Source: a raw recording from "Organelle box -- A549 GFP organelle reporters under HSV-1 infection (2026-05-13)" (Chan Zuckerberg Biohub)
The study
Live A549 human lung adenocarcinoma cells, each well carrying one of eight GFP organelle markers, are left uninfected or infected with mCherry-tagged herpes simplex virus 1 (HSV-1) at MOI 3 and imaged by spinning-disk confocal.

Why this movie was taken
It is one of 15 infected fields filmed with this marker (well B5); 8 uninfected fields (well A5) share layout and contrast. It was not chosen for what it shows and may be uneventful. Four panels show one field: top left, GFP-tagged RPL36, a ribosome marker (maximum projection, which may not span the cells' whole depth); top right, label-free phase reconstructed from brightfield; bottom left, the virus's mCherry, which fills infected cells; bottom right, Hoechst (DNA). The last three are single planes. There are 8 frames, at 0, 3, 6, 9, 12, 15, 18 and 21 h after virus was added; 0.352 µm per pixel. Cells can move, divide or detach unseen between frames. Fluorescence is shown at gamma 0.7 and the brightest parts can saturate; bleaching, drift and focus are not corrected. Fields of one well may overlap and are not independent replicates.

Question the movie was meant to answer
What, if anything, happens to the ribosome marker, cell shape, viral mCherry signal and nuclei over 21 h after HSV-1 is added?

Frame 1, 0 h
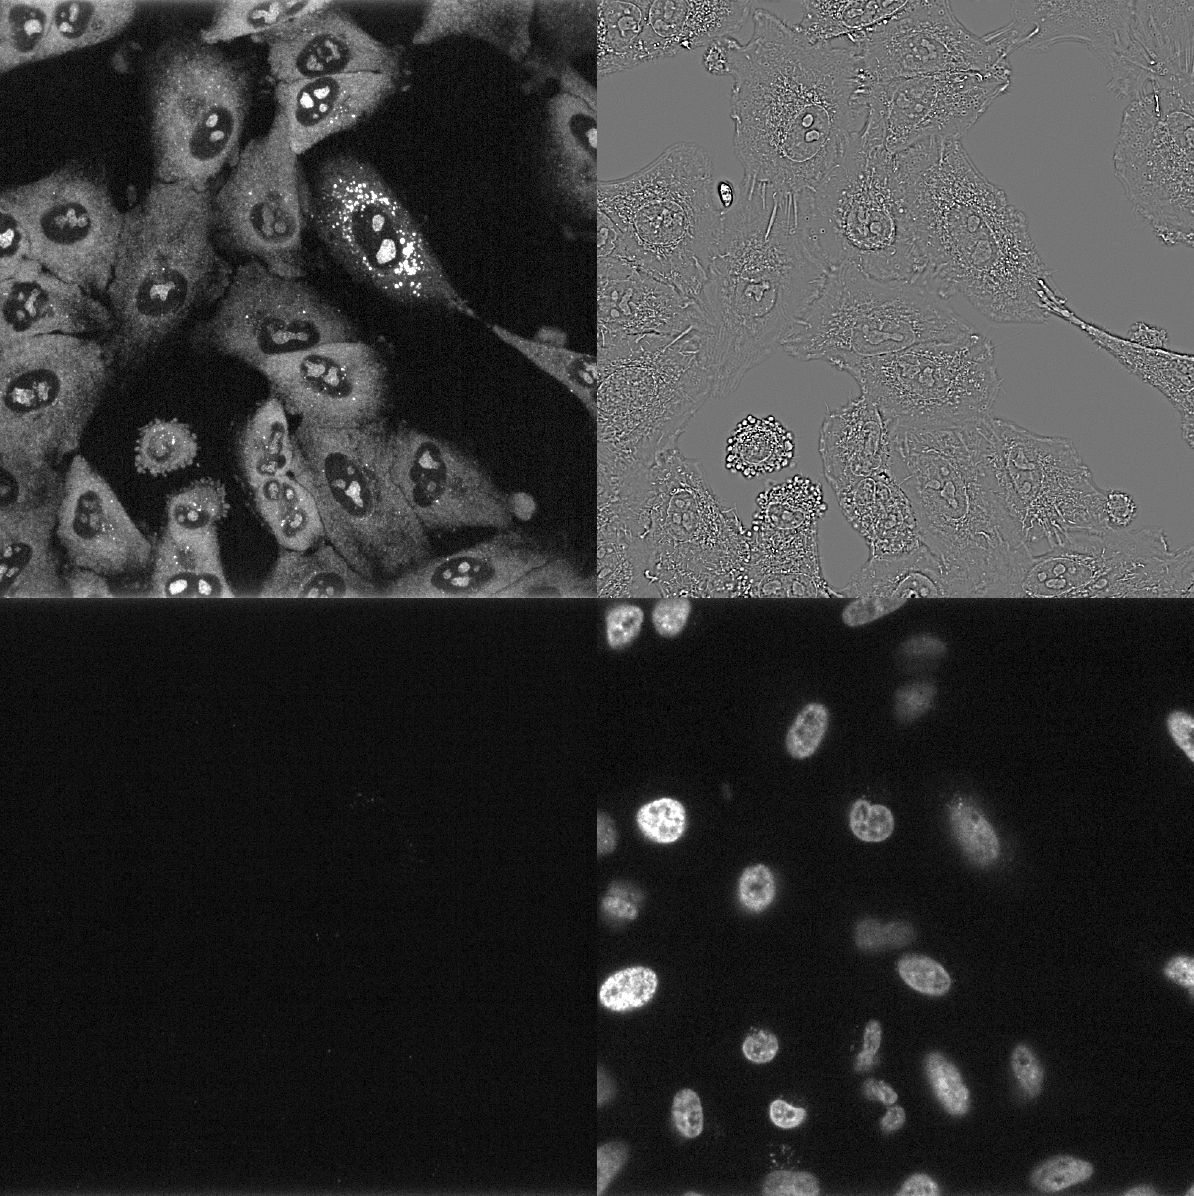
These A549 cells are making ribosomes along the usual route. RPL36, a large-subunit protein, is made in the cytoplasm, imported into the nucleus and built into pre-60S particles in nucleoli, which are then exported to translate mRNA. The tagged protein shows both ends of this path: it is concentrated in one to several nucleoli per nucleus and spread through the cytoplasm, while the nucleoplasm between stays dark, as expected if particles pass through without accumulating.

HSV-1 depends on these ribosomes, since it carries none. In other work it replicates its DNA in nuclear compartments that displace chromatin and disrupt nucleoli, while its Vhs protein degrades mRNA. The movie asks whether such takeover shows here.

For now the cells look uninfected. Most are flat and spread, with oval nuclei and textured chromatin, and no cell is filled with mCherry, as expected before viral genes have been expressed. The few faint mCherry specks could be incoming virus, but some lie over the cell with bright cytoplasmic RPL36 puncta, so autofluorescent lysosomes or bleed-through are also plausible. Two rounded, blebbing cells and a few lobed or fragmented-looking nuclei are already present, so this stress or abnormality cannot be credited to viral replication.

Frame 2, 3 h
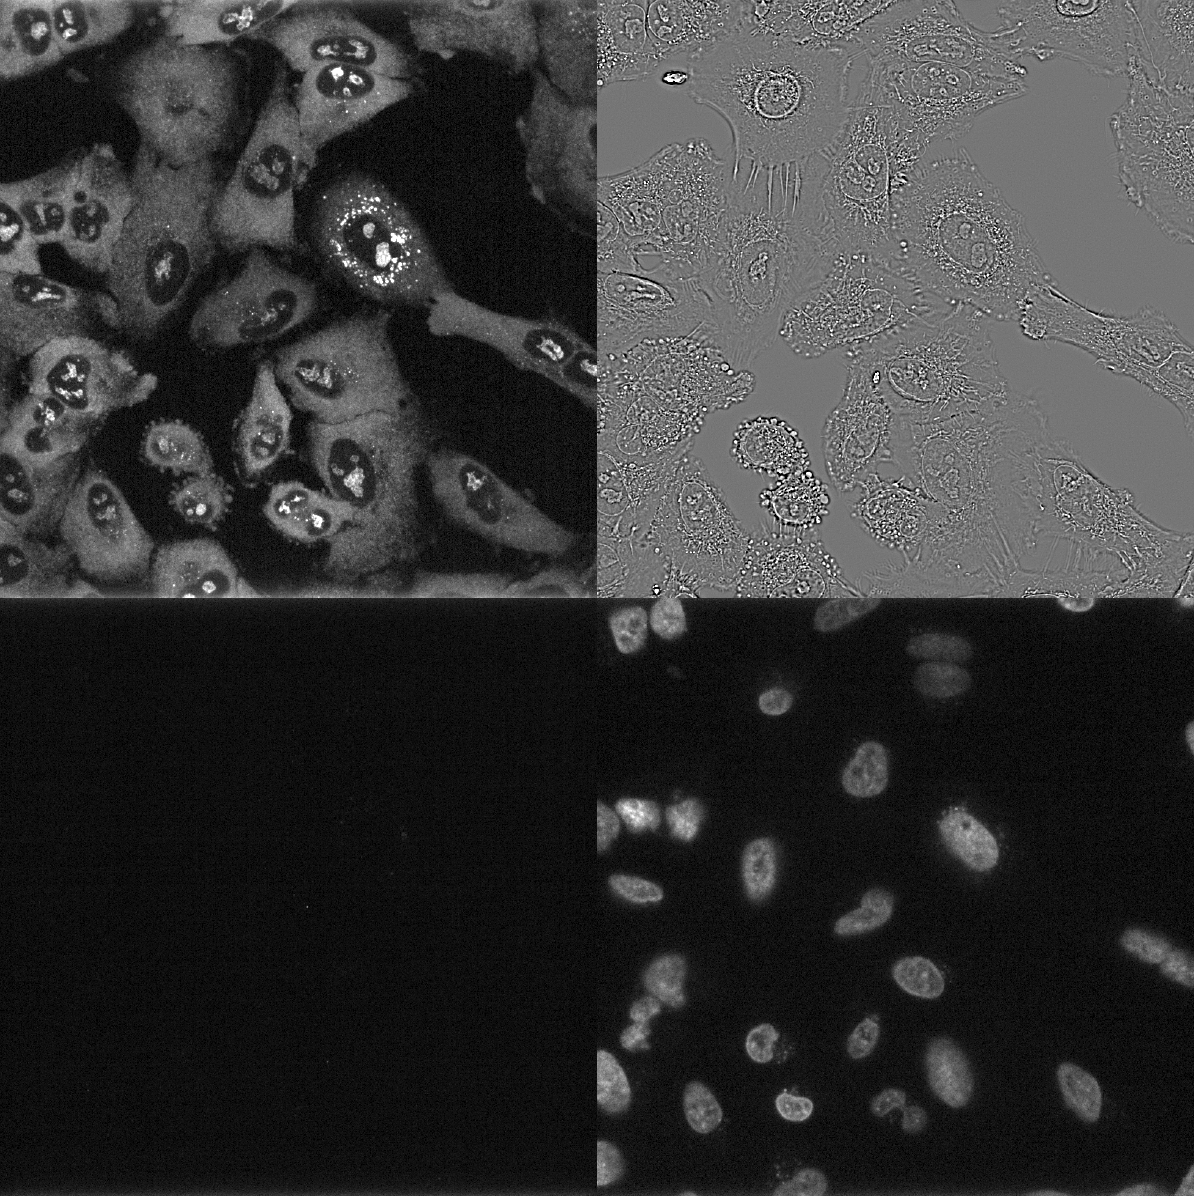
By 3 h no cell has filled with mCherry, so strong viral expression is not yet detectable, though early viral genes could be active below this limit. Host growth continues meanwhile. On the left, two large, Hoechst-bright nuclei have been replaced by clusters of smaller, irregular ones. The upper pair, each nucleus with RPL36-rich nucleoli, probably arose by an unseen division; the lower group is lobed and less certain.

Many nucleoli now look more branched, with bright RPL36 strands. Infection could be altering assembly, but cell-cycle stage or better focus could explain this. One upper cell has lost its visible nucleoli and nuclear exclusion of RPL36, and its DNA outline is smaller and rounder. Mitotic entry, injury or a nucleus raised beyond the projection are all possible.

In the puncta-rich cell, the granules have gathered around the nucleus, probably lysosomes carried inward along microtubules. The two rounded, blebbing cells persist.

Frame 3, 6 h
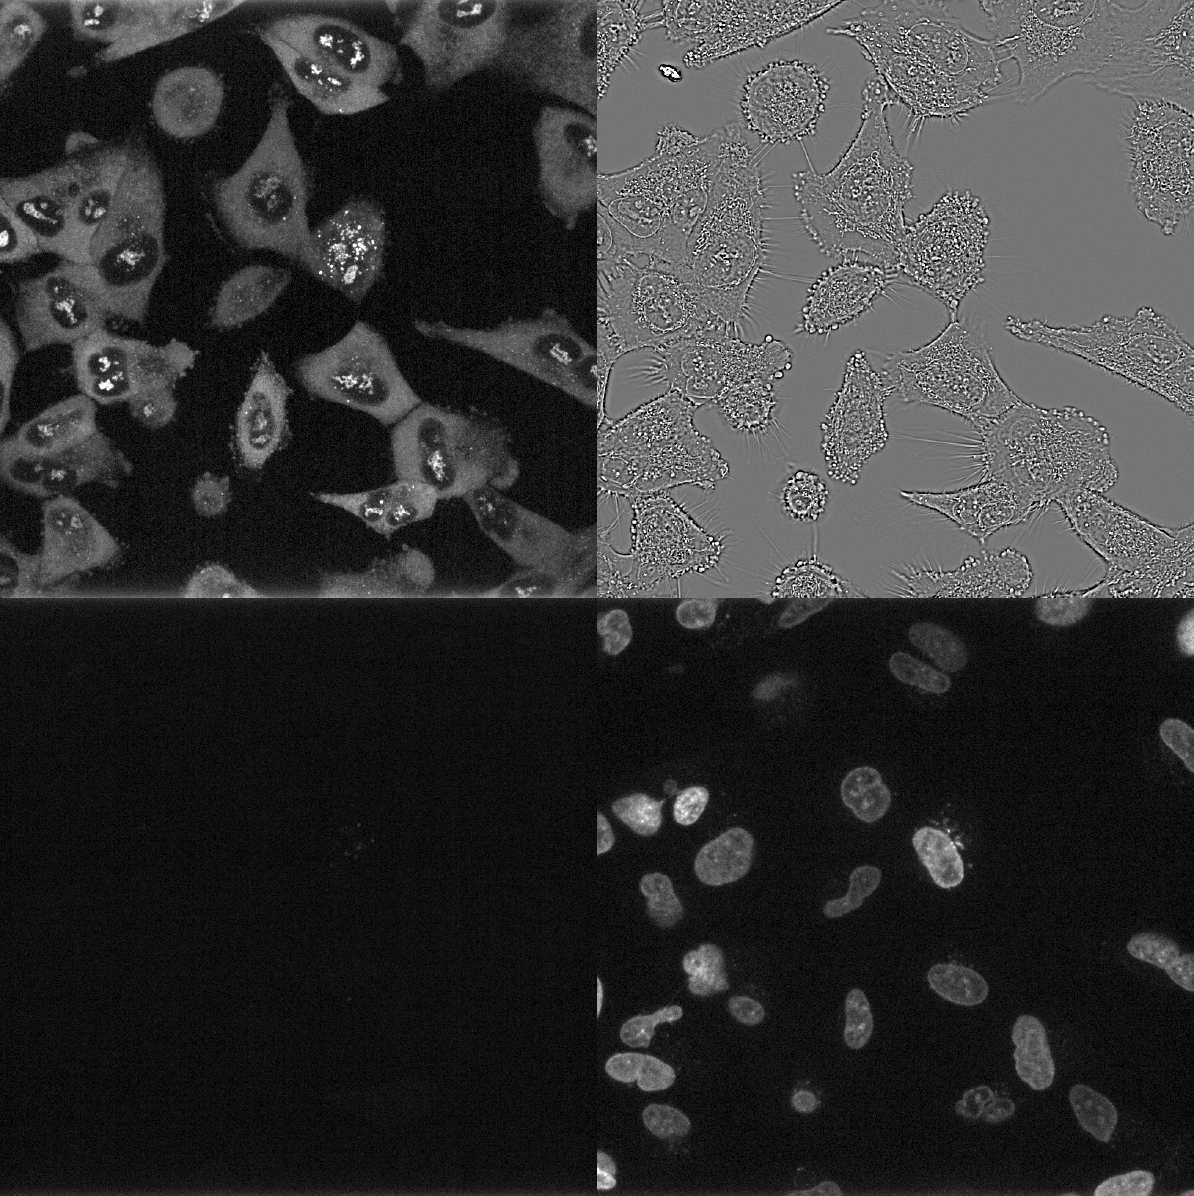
The A549 cells are losing their grip and contracting. Sheets that were broadly spread at 3 h have become narrower, knobbly-edged bodies with wider gaps, many trailing thin retraction fibres where membrane stays anchored, and cell cover falls from about 69% to 53% of the field. Weakened adhesions and actomyosin tension probably drive this. Two uninfected fields gain cover over the same interval, which favours infection over imaging stress.

Viral expression is just becoming detectable. The narrow cell with the lobed nucleus, low in the field, has a very faint mCherry fill above its neighbours, absent at 3 h; its chromatin already looks rim-like. It may have received more virus or started earlier.

Ribosome assembly sites mostly survive: RPL36 remains nucleolar in most nuclei, but many nucleoli are beaded or broken into granules, whereas uninfected nucleoli stay compact at 6 h. Assembly is therefore probably disturbed before most cells show mCherry. In the central spindle-shaped cell, nucleolar RPL36 and its dark nuclear surround have disappeared while DNA remains visible; nucleolar disruption or a thicker cell exceeding the projection could explain this. The upper cell that had already lost them is now rounded and blebbing, without visible mitotic chromosomes, though its DNA is out of focus.

The contracted puncta-rich cell carries specks in the RPL36, mCherry and Hoechst channels, favouring autofluorescent lysosomes over incoming virus.

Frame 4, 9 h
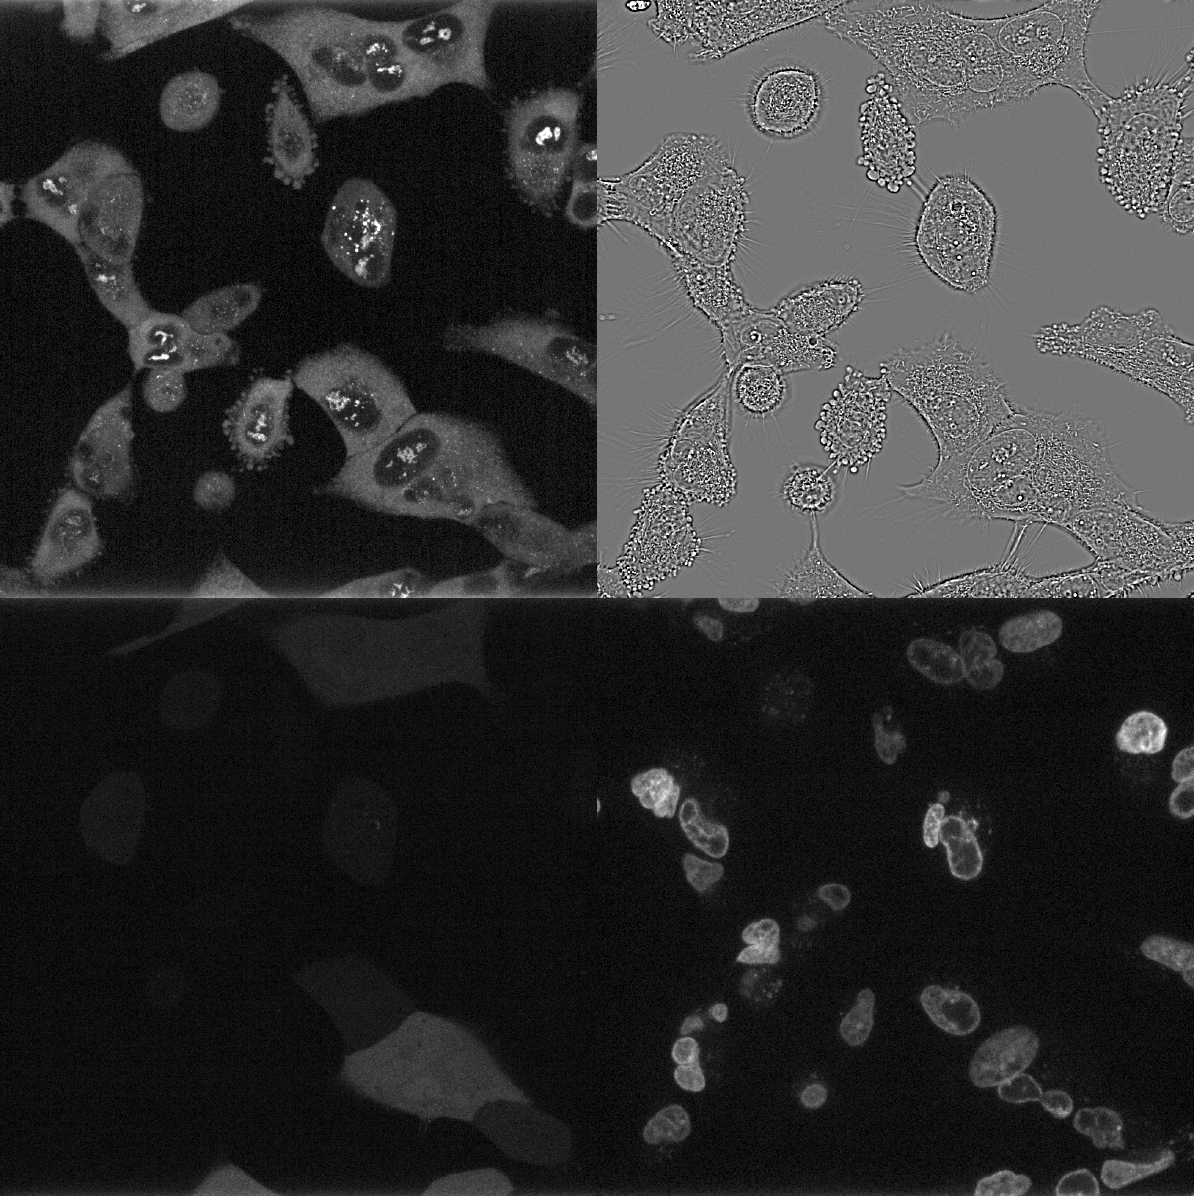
Several A549 cells have now made enough viral protein to be visibly infected. mCherry fills about a third of the cell area, most strongly a large lower cell, so infection is uneven, probably reflecting different viral doses or start times. Sharp steps in brightness between touching cells show that many contacts do not share cytoplasm.

Fusion is the likelier reading of the brightest body. The narrow cell that was first to glow at 6 h has no border left, and its small rimmed, RPL36-poor nuclei now lie beside a larger nucleus that is still textured with clustered nucleoli, as if an advanced infection had merged with a later one. In the upper body, nuclei that were separated by cell borders at 6 h share one evenly filled cytoplasm; those on its left have dimmed, scattered nucleoli while the right one keeps compact bright nucleoli. Viral glycoproteins could merge cells in this way, though overlap or unseen movement is not excluded.

The Hoechst-bright rims around darker interiors fit viral replication compartments pushing chromatin outward. RPL36 nucleoli in those nuclei have broken into granules or dimmed, suggesting disturbed ribosome assembly, while cytoplasmic RPL36 persists.

The brightest cells are broad and smooth-edged, so the 6 h contraction was not uniformly progressive. Heavily blebbing cells show little mCherry; they may be stressed, or infected with poor reporter expression.

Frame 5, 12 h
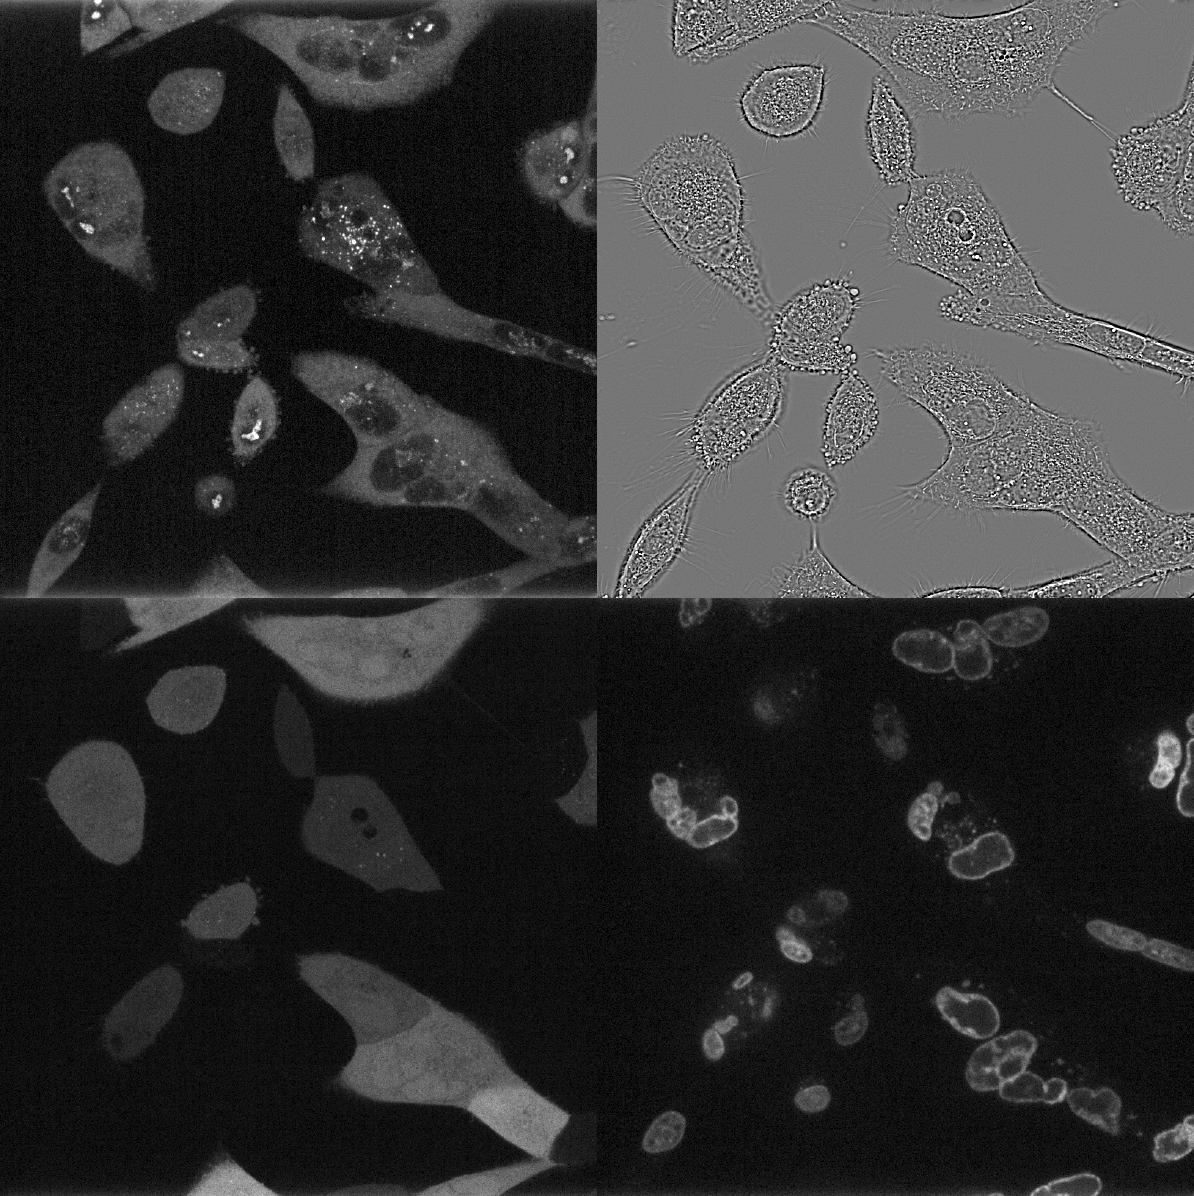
Viral expression is spreading and accelerating. mCherry now fills most cells, about three-quarters of the cell area, and the cell at the lower end of the lower chain has gone from dim to the brightest of that chain, as expected from late but vigorous viral gene expression.

In the strongly infected lower cells, Hoechst now forms thin rims and strands around larger dark interiors, while nucleolar RPL36 has dimmed and lies toward the nuclear edge. The large nucleus in the presumed fused body has now caught up with its smaller partners. Growing replication compartments are probably displacing chromatin and dismantling ribosome assembly sites. Some mCherry-negative cells, including a small blebbing one, keep bright nucleoli, but the mCherry-negative long-tailed cell has granular ones, so nucleolar change need not wait for visible mCherry. Cytoplasmic RPL36 remains, so existing ribosomes probably persist for viral translation.

On the left, mCherry confined to one oval cell at 9 h is now uniform across a body holding both nuclear groups, suggesting fusion, though independent expression or overlap is possible. Its surviving bright nucleoli could belong to a recently infected partner.

The upper narrow cell has lost its blebs and gained weak mCherry, so blebbing did not mark it as uninfected or irreversibly dying.

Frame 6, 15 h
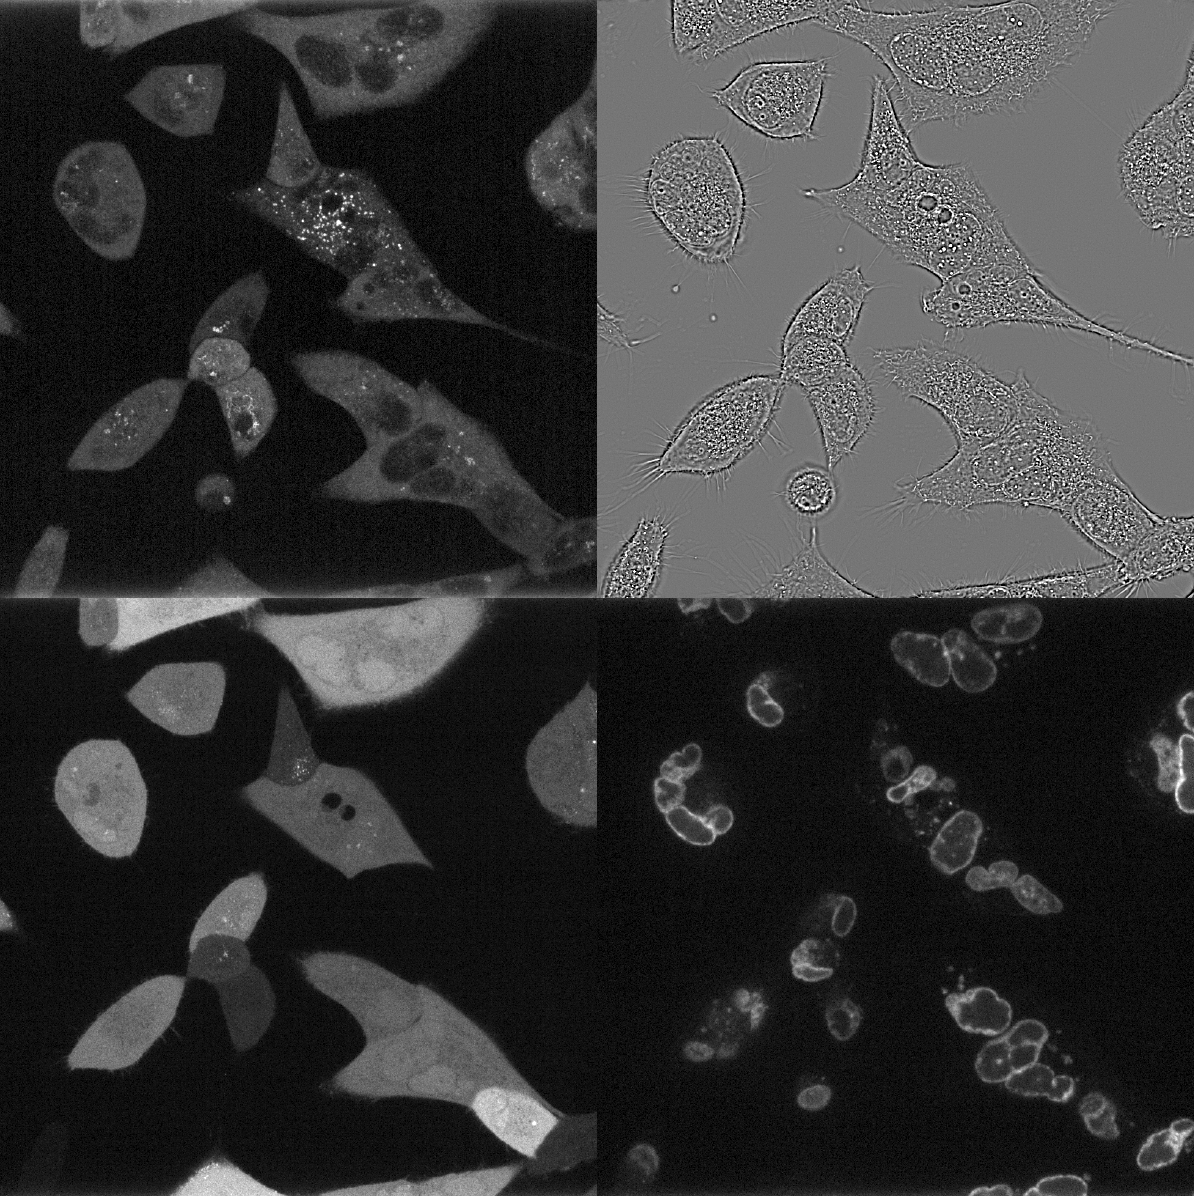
Infection is now overtaking the late responders, and ribosome assembly sites are failing with it or ahead of it. The right-hand cell and the lower cell of the small central cluster now have visible mCherry, and their bright nucleolar RPL36 has broken into granules or faded. The long-tailed cell has lost its bright nucleoli while its mCherry is still at background, so assembly can fail before the reporter is detectable, probably under earlier viral gene products. Uninfected cells keep compact nucleoli at this age, so time in culture does not explain it. The small round cell without visible mCherry keeps one bright spot about four times its cytoplasm, dimmer than at 12 h.

In the left cell, the surviving bright nucleoli have also gone, and Hoechst-rimmed, RPL36-poor interiors remain, consistent with viral replication compartments. Cytoplasmic RPL36 persists, so existing ribosomes have not vanished, though their activity is unseen.

In several heavily infected cells, nuclei now exceed the cytoplasm in mCherry, perhaps because enlarged nuclear compartments admit it freely. The upper narrow cell has gained fine mCherry specks over its nucleus.

The two large lower cells are drawing closer in mCherry, but the dimmer one is rising while the brighter one has not dimmed, and a border remains. Continued expression in separate cells explains this without fusion.

Formerly blebbing cells are smoother and the upper narrow cell has respread, so contraction was partly reversible.

